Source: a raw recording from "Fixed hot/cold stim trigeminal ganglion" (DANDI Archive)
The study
Larval zebrafish are imaged by two-photon microscopy while flowing water is warmed and cooled in a fixed sequence, to study neuronal responses to heat and cold. The target is the trigeminal ganglion, which holds the head's somatosensory neurons; the archive also names the lateral hypothalamus.

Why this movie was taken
It is one of several planes per fish, not chosen for its content, and may be uneventful. Fish 80, 5 days post fertilisation, nac -/-; Elavl3-H2B:GCaMP6s, plane index 3. The nuclear calcium indicator brightens with neuronal activity. The file name says 'vglut', possibly an unlisted second label. Single panel, grey; neighbouring brain and ganglia may be in view. 198 frames, 0-1073 s, each averaging 13 raw frames (5.4 s), so brief events are blurred; 0.434 µm per pixel, lightly smoothed, fixed contrast. No motion or bleaching correction: sideways or depth shifts can mimic activity. Water temperature: 24.8 °C at 0 s, 19.0 at 78 s, 25.1 at 117 s, 30.2 at 164-179 s, 28.8 at 196 s, 33.7 at 228 s, 31.9 at 319 s, 18.8 at 412 s, 18.1 at 499 s, 24.7 at 545 s, 25.5 at 627 s, about 32 at 663-737 s, 24.0 at 873 s, 18.4 at 924 s, 18.1 at 970 s, 28.1 at 1026 s, 25.5 at 1053 s, 31.4 at 1073 s.

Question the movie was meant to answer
Do nuclei in this plane change brightness with water temperature, and if so which, when and in which direction, as distinct from tissue movement?

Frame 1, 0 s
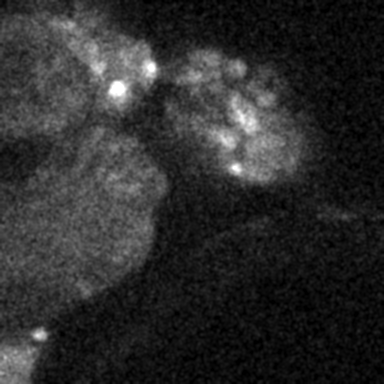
The cell cluster standing apart beside the brain is most likely the trigeminal ganglion, whose sensory neurons send one branch into the skin of the head and another into the hindbrain. In larval zebrafish, trigeminal neurons carrying the heat-gated channel TRPV1 are reported to respond increasingly from about 28 °C upwards, and larvae also avoid water a few degrees cooler than they were reared in (PMC4294643); which channel reports cold is less clear, and zebrafish TRPA1 appears to serve chemical sensing more than temperature. Opening such channels changes firing and lets calcium in, and the central branch passes the message to circuits that drive swimming. H2B-GCaMP6s reports that calcium inside the nucleus, so it follows firing with a lag of seconds. The warming and cooling sequence asks which neurons prefer heat, cold or change itself.

At 24.8 °C, before any cooling, the ganglion neurons already differ: an elongated group in its middle and a small spot at its edge are bright, while most neighbours are dim. This could reflect ongoing firing, unequal indicator expression or a second 'vglut' label, and one frame cannot separate them. The broad, evenly dim masses beside it are probably brain tissue with densely packed neurons. A smaller group wedged against the brain, perhaps another ganglion or part of this one, holds the two brightest spots, which could be very active, strongly expressing or unhealthy cells. This frame sets the baseline; no temperature response can be read yet.

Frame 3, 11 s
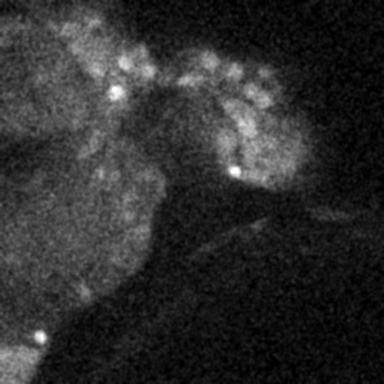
The tissue is probably shifting in depth relative to the imaging plane, so these 11 s show different slices through the neurons more than a change in their firing. Across the interval the ganglion's flank facing the brain thins out, separate round nuclei resolve along its outer rim, and the adjoining brain margin changes texture. A temperature response would alter brightness in selected nuclei without redrawing the outlines of two tissues at once. Slow settling of the mounted fish or thermal expansion could cause such a shift.

In the group against the brain, the two brightest cells fade stepwise while a nucleus between them emerges. Falling calcium could contribute, but the same shift would do this, so the earlier suggestion that they are very active stays untested. The ganglion's bright edge cell persists. A thin oblique strand becomes clearer below the ganglion; H2B labels nuclei, so it may be autofluorescent tissue, flattened nuclei or a nerve carrying the possible second label. No temperature-linked response can be assigned.

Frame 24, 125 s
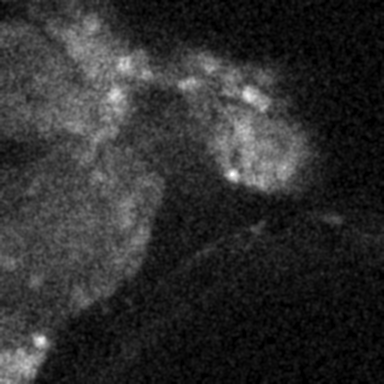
The ganglion gives its first cold-linked signals as the water cools to 19.0 °C, although the tissue also shifts with the cooling. The outer cell of the rim pair brightens from 65 s and peaks at 71 s, and a neuron low in the arm toward the brain peaks at 82 s; the mid-ganglion neuron rises over the same period. All fade by 103-109 s, when the water is back near 25 °C. Cold-driven firing fits this, particularly because the cells peak at different moments and a single refocus should move them together.

Displacement remains a serious rival. The slice of brain and ganglion changes between 76 and 98 s and is restored by 103-109 s, and the tissue creeps sideways by about a micrometre as the water cools, then back as it warms. This return argues against the slow, one-way settling suggested earlier, and it means movement can follow temperature. The cell beside the brain brightens most at 82-93 s, in step with the slice change, so refocusing probably explains it.

The best cold candidate is a cell in the bright cluster at the brain's far edge. It flares briefly at 60 s, dims by 71 s, then stays very bright from 76 to 103 s and fades by 109 s, while the bright nucleus next to it changes far less. Two separate episodes in cooling water suit firing, but one cold period cannot establish tuning.

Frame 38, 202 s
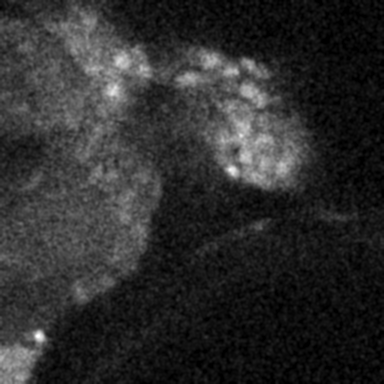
Warming to about 30 °C produces no clear, sustained rise in the ganglion nuclei that can be followed. From 125 to 191 s the ganglion and brain keep largely the same outlines, making this the fairest comparison so far. Heat-sensitive neurons may lie outside this slice, need hotter water or respond too briefly to stand out. One brief event does occur: a neuron beside the small gap in the ganglion lights up for a single 5 s frame at 158 s, with the water near 29 °C, and is back to baseline at 163 s. Zebrafish trigeminal neurons carrying TRPV1 are reported to respond from about 28 °C (PMC4294643), so a heat-evoked burst is possible, but the ganglion also moves by about half a micrometre in that step. The ganglion's bright edge cell peaks near 136 s and then weakens; cooling-preferring activity could do this, but so could a small displacement.

By 202 s, after a dip to 28.8 °C and with warming resumed, several ganglion nuclei become distinct and a pair brightens at the outer rim, while the neuron beside the gap brightens slightly again. Heat-evoked calcium is possible. However, the formerly brightest rim nucleus dims, while the brain margin, its far-edge cluster and the thin strands also change and the tissue shifts sideways. Another depth shift therefore explains most of this.

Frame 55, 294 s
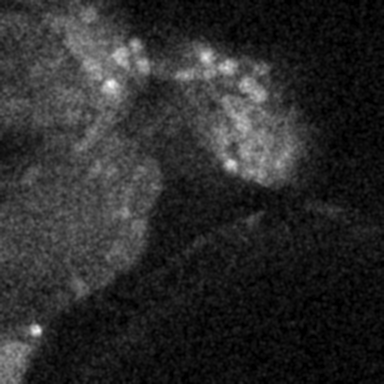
Two ganglion neurons on the outer rim probably fire brief, separate bursts in hot water, giving the most convincing calcium signals so far in this plane. One outermost nucleus brightens within a single 5 s step at 256 s and is dim again by 272 s; the outer cell of the neighbouring pair flares at 278 s and fades over about 16 s to 294 s. Nearby nuclei and the ganglion edge change little during each flare, so refocusing explains these poorly, though a very local displacement remains possible. Their heat dependence is unproven: the water peaked at 33.7 °C at 228 s without a rise in either cell, and both flares come later, as it settles slowly from 32.5 toward 32 °C. Delayed heat-driven bursts, spontaneous firing or a response to slight cooling could all fit.

A different neuron, beside the gap in the ganglion, behaves more like a heat-linked cell. It lights up for single frames at 218, 229, 240, 251, 267 and 289 s, repeating what it did at 158 s, and each time it is dim again within 5 s or so. The ganglion jumps by almost a micrometre at 218 and 289 s but hardly at 229, 240 and 267 s, so refocusing cannot account for all of them. Heat could drive the cell directly, or provoke small twitches that excite it.

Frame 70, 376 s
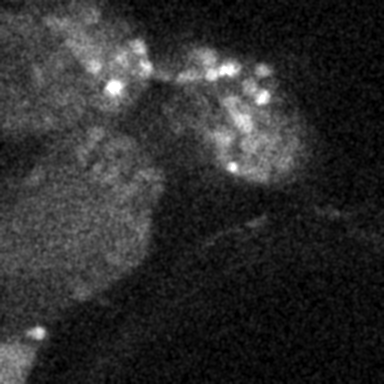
Rim and arm neurons of the ganglion probably begin a cooling response as the hot plateau ends: the water is 31.9 °C at 319 s, 29.8 at 340 s and about 24 at 376 s. The pair's outer cell jumps at 316 s and the outermost nucleus at 321 s, while a nucleus further along the rim climbs to a plateau by 327 s; all three stay bright to 376 s. The brain slice hardly changes between 305 and 327 s, so refocusing explains these steps poorly. Neurons low in the arm toward the brain join from about 354 s. Another plane through this fish's ganglion shows the same rim and arm brightening over the same cooling ramp, which strengthens a cold or heat-offset response. The first step comes just before appreciable cooling, however, so the trigger could also be spontaneous, and one arm nucleus bright at 305 s fades meanwhile.

From 338 to 376 s, the cell beside the brain, the mid-ganglion group and the edge cell brighten together and progressively while the brain margin changes. The tissue is therefore also drifting in depth as the water cools, and that drift, more than firing, may explain these cells. Staggered, single-cell steps are the better evidence for calcium here; the parallel slow rises are the weaker.

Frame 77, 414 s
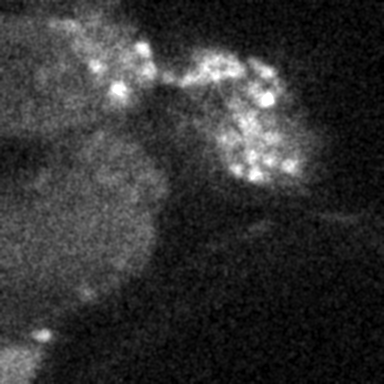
Cold water now holds a whole row of ganglion neurons bright, from the rim along the arm toward the brain, and adds the mid-ganglion neuron. The arm nuclei, which began brightening as cooling started, remain bright to 18.8 °C, with neighbours taking over from one another along the row. The mid-ganglion nucleus brightens from 392 to 403 s and holds at 409 s. The ganglion outline, brain margin and strands keep nearly the same form over those steps, and the edge cell does not brighten with it, so cold-driven firing fits, though slow refocusing since 338 s contributes to the general brightness. The rim pair's outer cell has been bright since the start of cooling, which suits a cooling response better than a heat response.

At 414 s, a cluster of nuclei at the ganglion's end opposite the rim lights up within a single 5 s step. The tissue moves sideways by about half a micrometre to a micrometre in the same step, as a twitch would do. Yet the texture of the brain slice is no more altered than between ordinary neighbouring frames, and the rim, arm and edge cells stay recognisable, so a jump to a different depth does not explain the cluster well. Shared firing is more likely: a twitch strains the skin and could excite many touch-sensitive neurons at once, and the arrival of the coldest water is an alternative trigger.

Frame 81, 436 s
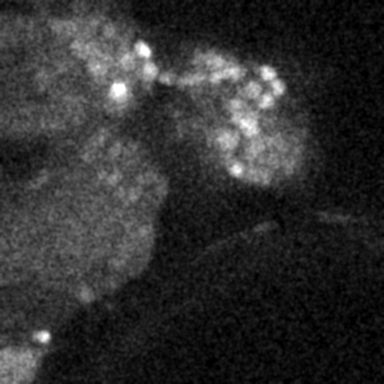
The cluster opposite the rim falls silent, and a calcium transient decays in one rim neuron, while the ganglion sits in steady cold near 18.7 °C. The cluster stays bright at 419 s and has gone by 425 s. The tissue has not moved back by then: brain and ganglion keep the sideways position they took at 414 s, with only slight relaxation by 436 s, and the brain slice looks the same. Loss of the cluster without a return of the tissue favours a brief shared burst of firing over displacement.

The same event recruits neurons at the rim. A nucleus just below the outermost one, almost invisible before, reaches full brightness at 419 s and then loses nearly half of its extra signal by 436 s, as expected of falling nuclear calcium. Its neighbours do not share this course: the outermost nucleus is also brightest near 419-425 s but declines only a little, the arm row dims modestly, and the mid-ganglion cell and the bright cell beside the brain hold up. A twitch or touch-like input could have excited the cluster and this rim cell together, on top of a slower cold response in the arm and rim. Cold alone could be the trigger, but the water had been cooling for over a minute before this abrupt onset.

The mid-ganglion neuron remains a cold candidate. Rewarming must test it.

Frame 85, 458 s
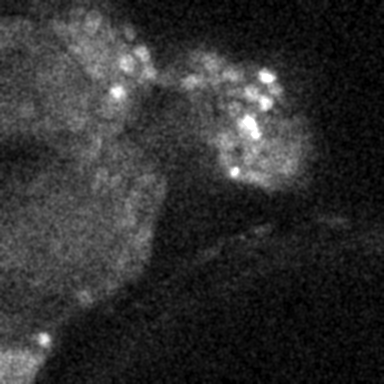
The ganglion stays in steady cold near 18.5 °C, and its mid-ganglion neuron brightens again, although the tissue is also drifting slowly in depth. That nucleus looks dimmer and more compact at 447 s, then jumps by 452 s and holds at 458 s with a small bright neighbour at its end. The rim changes much less in that step, so a renewed calcium rise is plausible. With no change in temperature to trigger it, this would be intermittent firing during sustained cold. However, a gap opens among adjacent cells at the same time, and an elongated bright group was already there at 24.8 °C, so cold specificity is weaker than I suggested.

Two processes shape the rest. The brain slice changes steadily from 441 s, and the bright cell beside the brain dims slightly while separate round nuclei resolve nearby, as refocusing would produce. But the rim neurons part company: the nucleus below the outermost one keeps losing signal to 458 s while the outermost nucleus beside it stays fully bright. Such selective loss supports falling calcium after the burst at 419 s. The arm row also keeps fading, which could be adaptation to steady cold, refocusing or both; the same arm fades in sustained cold in another plane of this fish.

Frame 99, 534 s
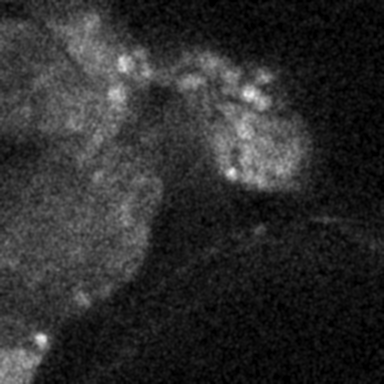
The mid-ganglion neuron loses its brightness while the water is still cold, probably because its nuclear calcium falls as a burst ends. It is still bright at 468 s, much dimmer at 485 s and nearly level with its neighbours by 496 s, yet the water measures 18.1 °C at 499 s. The ganglion outline, edge cell and small gap near this neuron persist, so gross displacement is unlikely, though the more even texture of the ganglion body suggests some refocusing. Rewarming therefore cannot have ended this signal; adaptation to steady cold or intermittent firing independent of temperature would fit.

The outermost rim neuron behaves differently. It stays fairly bright through the cold to 496 s, then drops by 523 s, as the water warms from 18.1 °C at 499 s to nearly 22 °C. Loss of cold drive fits well, because this neuron had been bright ever since cooling began at 321 s, its brief flare in hot water aside. The neighbouring outer cell of the pair declines over the same period, also back near its warm-water level by 523 s, while the inner cell holds and now dominates. One cooling cycle cannot separate a true cold response from a displacement that reverses on rewarming.

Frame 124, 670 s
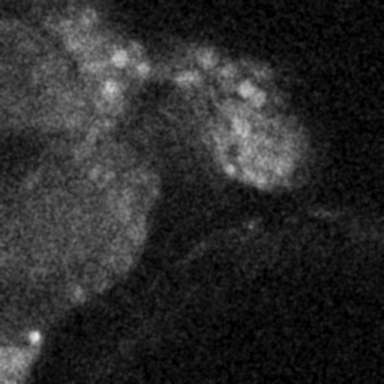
The cluster of neurons at the ganglion's end opposite the rim fires again, abruptly, at a steady 25 °C. About six nuclei are at baseline at 588 s, intensely bright at 594 s, weak at 599 s and gone by 605 s, in much the same arrangement as at 414 s. The edge cell and rim pair stay in place at 594 s, and the brain slice at that moment is unchanged. The slice shifts only in the next frame, when most of the cluster's signal has already gone, so displacement cannot explain its appearance. With temperature almost constant, cooling cannot be the trigger; a spontaneous twitch, with touch-like excitation of many sensory neurons and slight movement of the tissue afterwards, fits best.

At 599 s the cell beside the brain, the edge cell and several mid-ganglion nuclei brighten together while the rim pair dims and the brain margin becomes smoother. Most of this reverses by 626-648 s, so it is the passing depth shift, and it shows that movement needs no temperature change.

The ganglion neurons show no clear heat response yet: the water passes 30 °C only after 650 s and reaches 32.1 at 663 s, and none of the followed nuclei brightens by 670 s. The edge cell dims from 626 to 670 s as the water warms, as it did in the first warming; heat-suppressed firing or local displacement could do this.

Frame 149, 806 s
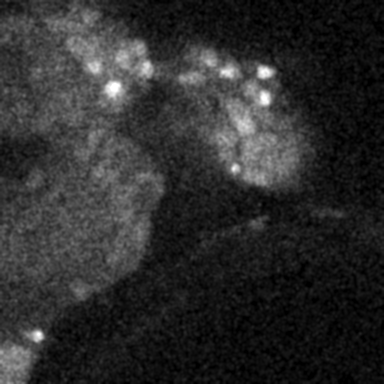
Outer-rim ganglion neurons switch on together as the water cools, repeating what they did at the start of the first cooling. The water leaves its 32 °C plateau after 737 s, passes 30 °C at 769 s and is near 26 °C at 806 s. Both cells of the rim pair brighten at 768 s, the outermost nucleus joins by 773 s, and the outer and outermost cells stay bright to 806 s, while the inner cell falls back by 784 s. A cooling or heat-offset response fits better than a delayed heat response, because these cells were quiet for more than 70 s at 32 °C. Rim and arm neurons also brighten during this cooling in another plane of this fish and in another larva.

Depth movement remains a rival. From about 773 s the brain margin changes shape, and the mid-ganglion group, edge cell and cell beside the brain brighten or sharpen together. The rim cells' step begins before most of that change and differs from cell to cell, so drift is unlikely to be the whole explanation.

In the hot water two other neurons are active. An arm nucleus steps up at 703 s, again at 752 s, and falls once cooling is under way. The neuron beside the ganglion's gap lights up for single frames at 724, 752 and 768 s, all above 30 °C, as it did in the first hot period; brief heat-linked bursts or small twitches could produce this.

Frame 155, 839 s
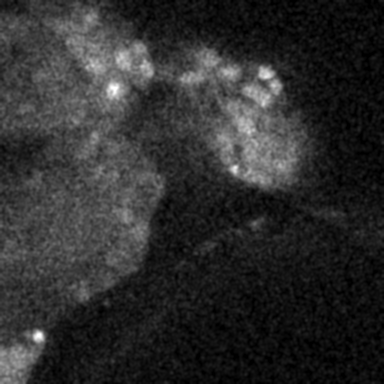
The outer-rim neurons that switched on with cooling now lose their signal as the cooling almost stops, which suits cells that respond to falling temperature more than to cold itself. The water drops about 0.1 °C each second until 810 s, then only about 0.025 °C each second. The outer cell of the pair drops sharply between 806 and 812 s and settles nearly level with its inner partner, while the outermost nucleus fades gradually from 817 s and is still moderately bright at 839 s. The brain outline and edge cell stay nearly in place during the first drop, so gross displacement explains it poorly. The different schedules suggest separate bursts or unequal adaptation, and spontaneous endings remain possible.

Slow refocusing probably adds to the later changes: the gap in the ganglion widens, and the cell beside the brain and the rim nucleus nearer the arm also dim. By 839 s the nucleus just below the outermost one brightens again. It was last strongly bright at 419-436 s, after the cluster burst in the cold, so renewed firing is plausible, though a nucleus drifting into the plane could look the same.

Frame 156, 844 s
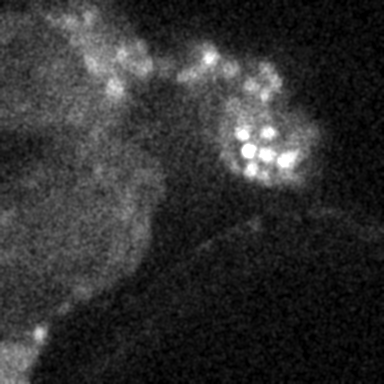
The same group of about six neurons at the ganglion's end opposite the rim becomes intensely bright within one 5 s step, as it did at 414 and 594 s. The water is near 24.7 °C and cooling only slowly, and the 594 s event came at steady temperature, so cooling is unlikely to be the common trigger. The ganglion jumps by about 1.7 µm and the brain by about 0.9 µm in this step, as expected of a twitch, which could excite many touch-sensitive neurons at once.

Displacement is clearly larger here than at 594 s: the edge cell is lost from its former place, the gap in the ganglion disappears, the outermost rim nucleus and the cell beside the brain dim, and the brain slice changes. Movement may therefore help to bring these cells into the plane. Yet they outshine nearly all others in the ganglion, and the same cells lit up at 594 s before any change of slice, so I favour real, shared firing together with movement. One arm nucleus doubles its brightness in the same step, which could be part of the same burst or the new slice. If the cluster fades while the tissue stays displaced, firing is the better explanation.

The nucleus below the outermost one changes little in this step.

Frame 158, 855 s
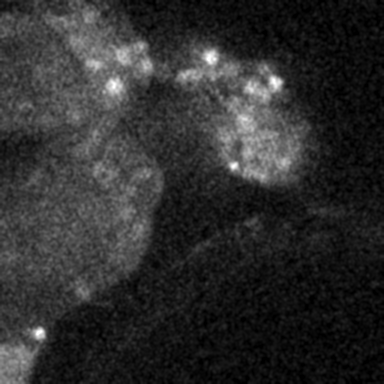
The clustered neurons lose their signal while the ganglion is still displaced, so their fading looks more like the end of a shared burst than a return of the tissue. They remain bright at 850 s, somewhat weaker in places, and are close to baseline by 855 s. The ganglion at 855 s has given back almost none of its 844 s sideways jump and relaxes only slowly. Depth is less certain: the edge cell begins to reappear at 850 s and is restored by 855 s, as are the gap and the cell beside the brain, so part of the original slice has returned. But at 850 s the edge cell and the bright cluster are visible together, which a simple exchange of slices would not allow. A twitch that excited these cells, with partial refocusing afterwards, fits best.

One arm nucleus and the rim nucleus just below the outermost one both peak at 850 s and weaken by 855 s, while the outermost nucleus itself keeps fading. The same lower rim nucleus lit up at 419 s, straight after the first cluster burst, so a brief calcium rise triggered by the same event is plausible. Both cells could instead be best centred in the plane midway through the movement; continued fading in stable tissue would favour calcium.

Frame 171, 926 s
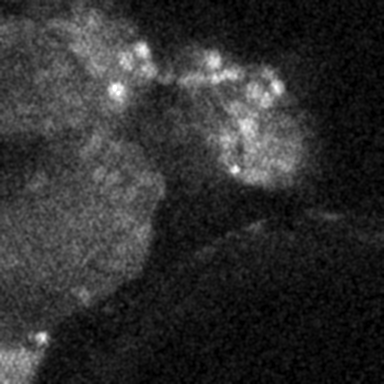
Cooling toward 18.4 °C brings a second cold response in the arm of neurons reaching toward the brain, with no ganglion-wide activation. The neuron just on the rim side of the bright arm nucleus is faint at 855 s, distinct by 893 s and brightest around 915-920 s, following the water down from 24.0 °C at 873 s. The brain slice, edge cell, gap and ganglion outline change little until 910 s, so rising calcium fits better than refocusing. The same arm brightened during the first cooling, and arm and rim neurons brighten at this phase in another plane of this fish. By 926 s its signal has merged into a thin row of nuclei as the slice begins to shift, so drift adds to the latest change.

The rim divides. The nucleus below the outermost one dims to 866 s, as expected of falling calcium after its 850 s peak, then brightens again by 888 s and stays bright, which suits a cold response. The outermost nucleus, bright in the first cold period, stays dim, so individual rim cells do not repeat exactly.

The mid-ganglion neuron strengthens modestly from 877 to 926 s, weakly echoing its first-cycle cold signal. The edge cell and the cell beside the brain recover too, so refocusing probably contributes to these.

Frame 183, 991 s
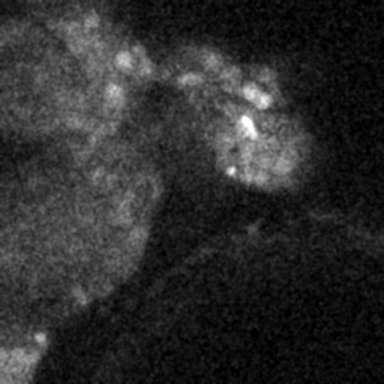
One mid-ganglion neuron, perhaps with a close partner, probably fires strongly at the very end of the second cold period, repeating its first-cycle signal. Its elongated nucleus is only moderately bright at 970 s, with the water at 18.1 °C, then jumps by 975 s, just as rewarming starts, and holds at 991 s, when the water is already near 23 °C. The edge cell, gap and nearby ganglion outline barely change in that step, so a nuclear calcium rise fits better than gross refocusing. In the first cycle its strongest burst began in steady cold, so neither cooling nor the onset of warming explains both. Intermittent firing favoured by prolonged cold is the simplest reading; a response to the start of warming remains possible here.

The rim neurons hand over from one to another. From 948 to 975 s the nucleus below the outermost one loses about half its signal, while the rim pair strengthens, its outer cell peaking at 964-975 s and then declining as the water warms. That cell was also bright in both earlier cold episodes of the first 500 s, so it is a repeatable cold candidate. The arm row and the cell beside the brain fade over the same time, partly before rewarming; adaptation to steady cold and slow depth drift could both contribute, and similar arm fading accompanied the 452 s jump.

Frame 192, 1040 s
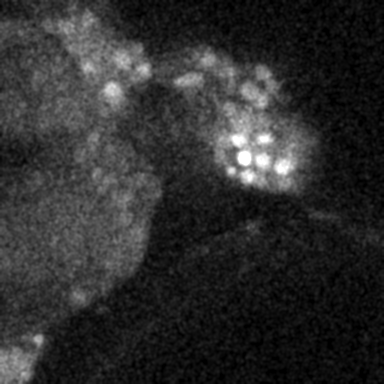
About six neurons at the ganglion's end opposite the rim probably fire nearly together, as they did at 414, 594 and 844 s. The one beside the gap brightens first, at 1035 s, and the rest join by 1040 s. The edge cell stays in place and the gap remains recognisable, so displacement alone fits poorly and calcium entry seems likelier. Movement accompanies it: in the 1040 s step the ganglion shifts by about 0.8 µm, the brain slice changes, new nuclei resolve beside the brain and along the outer rim, and the rim pair softens. The staggered start, with one cell leading while the slice is still unchanged, also favours firing. The water is cooling slowly, from 28.1 °C at 1026 s toward 25.5 at 1053 s, but the 594 s event came at constant temperature, so a twitch exciting touch-sensitive neurons is a better common cause than cooling.

The mid-ganglion neuron loses its signal between 991 and 997 s, as the water passes from about 23 to 25 °C, and then stays dim with the gap and outline largely unchanged. Warming could have ended its firing here, but in the first cycle it fell silent in steady cold, so the coincidence is not enough. The nucleus below the outermost rim cell and the arm neurons also reach their warm-water baseline by about 1008 s, as expected if cold had sustained them.

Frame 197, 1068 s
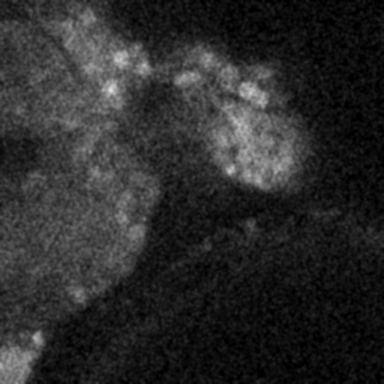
The clustered neurons lose nearly all their extra signal in one 5 s step: all are bright at 1040 s and close to level with their neighbours by 1046 s. This is faster than the rim flare at 278 s, which took about 16 s to fade, so it is quick for nuclear calcium clearance alone. Yet displacement does not explain it well either. The edge cell and gap barely move, the brain slice at 1046 s closely matches the one at 1040 s, and the ganglion gives back less than half of its small 1040 s shift. The clusters at 419 and 850 s likewise ended with the tissue still out of place. A very brief burst, averaged within a frame, with slight local refocusing is the most likely reading; displacement may have shortened it but probably did not create it.

The water rewarms from 25.5 °C at 1053 s through about 29 °C at 1068 s without a clear heat response. The rim pair holds its brightness while the neighbouring outer nucleus fades, which could be refocusing, and the mid-ganglion and gap-side neurons stay quiet. With so little time in warm water, this cannot exclude the brief flashes that the gap-side neuron gave in both earlier hot periods.

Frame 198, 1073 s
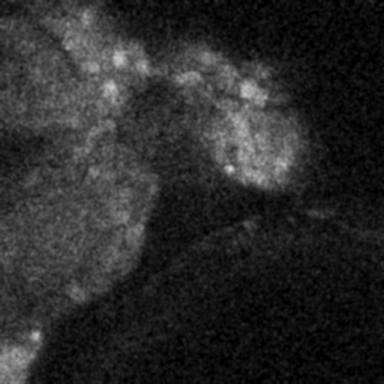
The ganglion neurons show no clear heat response as the water reaches 31.4 °C. The rim pair stays bright with little change, the outermost rim and mid-ganglion neurons do not flare, and the arm nuclei soften slightly. A nucleus emerges beside the brain, the brain margin smooths and a strand below the ganglion comes into focus, so a small depth shift explains these changes better than firing. The recording ends too early to see whether the gap-side neuron would resume the brief flashes it gave in both earlier hot periods.

Across the movie, the rim and arm neurons are the best cooling candidates: several brightened as the water cooled in each of three cooling phases, often in single-cell steps, and faded when cooling slowed or the water rewarmed. The mid-ganglion neuron is also linked to cold, though it was intermittent and already bright at baseline. The neuron beside the gap is the only heat-linked candidate, because its solitary flashes came only in warm water. The cluster opposite the rim fired four times, once at constant temperature, and probably reflects twitches more than temperature. The tissue itself also moved with temperature, so two main cycles without motion correction cannot firmly establish tuning for any single cell.

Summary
The trigeminal ganglion's sensory neurons carry signals from the head's skin to the hindbrain; H2B-GCaMP6s reports their activity as nuclear calcium. Here the ganglion showed no response shared by all its cells. Instead, three kinds of activity appeared on top of tissue movement.

Rim and arm neurons brightened as the water cooled: around 65-90 s, from 316 s into the cold, at 768-839 s, and again from about 880 s. Several switched on in single-cell steps. Two rim cells lost signal after 806 s, when cooling slowed, and most returned to baseline on rewarming. A mid-ganglion neuron joined them, bright at 403-474 s and 975-991 s, but it fell silent in steady cold the first time.

About six neurons opposite the rim lit up together for one or two frames at 414, 594, 844 and 1040 s. At 594 s the temperature was constant and the slice unchanged, so neither cooling nor displacement explains them.

One neuron beside a gap in the ganglion flashed alone, for single frames, only in water of about 28 °C or more. Two rim cells also flared briefly at 256 and 278 s, near 32 °C.

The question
Partly yes. Rim and arm nuclei brighten with cooling, and another plane of this fish and another larva show the same kind of response in a similar place, so cooling-activated neurons are likely. A few cells respond more to falling temperature than to cold itself. The gap-side neuron is the only heat-linked candidate, through brief flashes at 158-316 and 724-768 s. The edge cell dims in warm water, but drift could cause that. The main limit is that tissue movement also follows temperature: its sideways position tracks the water closely over about 4 µm, and similar slices recur during cooling. Slow rises shared by many cells, such as those beside the brain at 338-376 s, are therefore weak evidence; staggered single-cell steps are stronger. No individual cell is proven to be temperature-tuned.

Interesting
1. The cluster opposite the rim fires at unrelated temperatures, usually with a small jolt of the tissue, and lit up at different times in another plane of this fish. These neurons may be touch-sensitive cells excited by twitches. Confidence that they truly fire together is moderate to high, but low for the cause. Fast imaging with tail tracking, repeated under paralysis, would test it.

2. Rim and arm neurons may report the rate of cooling. Some switch on within a few degrees of leaving a hot plateau and fade when cooling slows, while others stay bright in steady cold. Confidence is moderate for cooling, low for rate. Ramps of different speed between the same temperatures, with a calcium-independent nuclear label, would separate rate, cold and displacement.

3. The gap-side neuron flashes alone in warm water but also joins the cluster. Heat may drive it directly, perhaps through TRPV1, which is reported to excite zebrafish trigeminal neurons from about 28 °C (PMC4294643), or heat may provoke twitches that excite it. Confidence is low. Imaging paralysed TRPV1 mutants during heating would distinguish these.

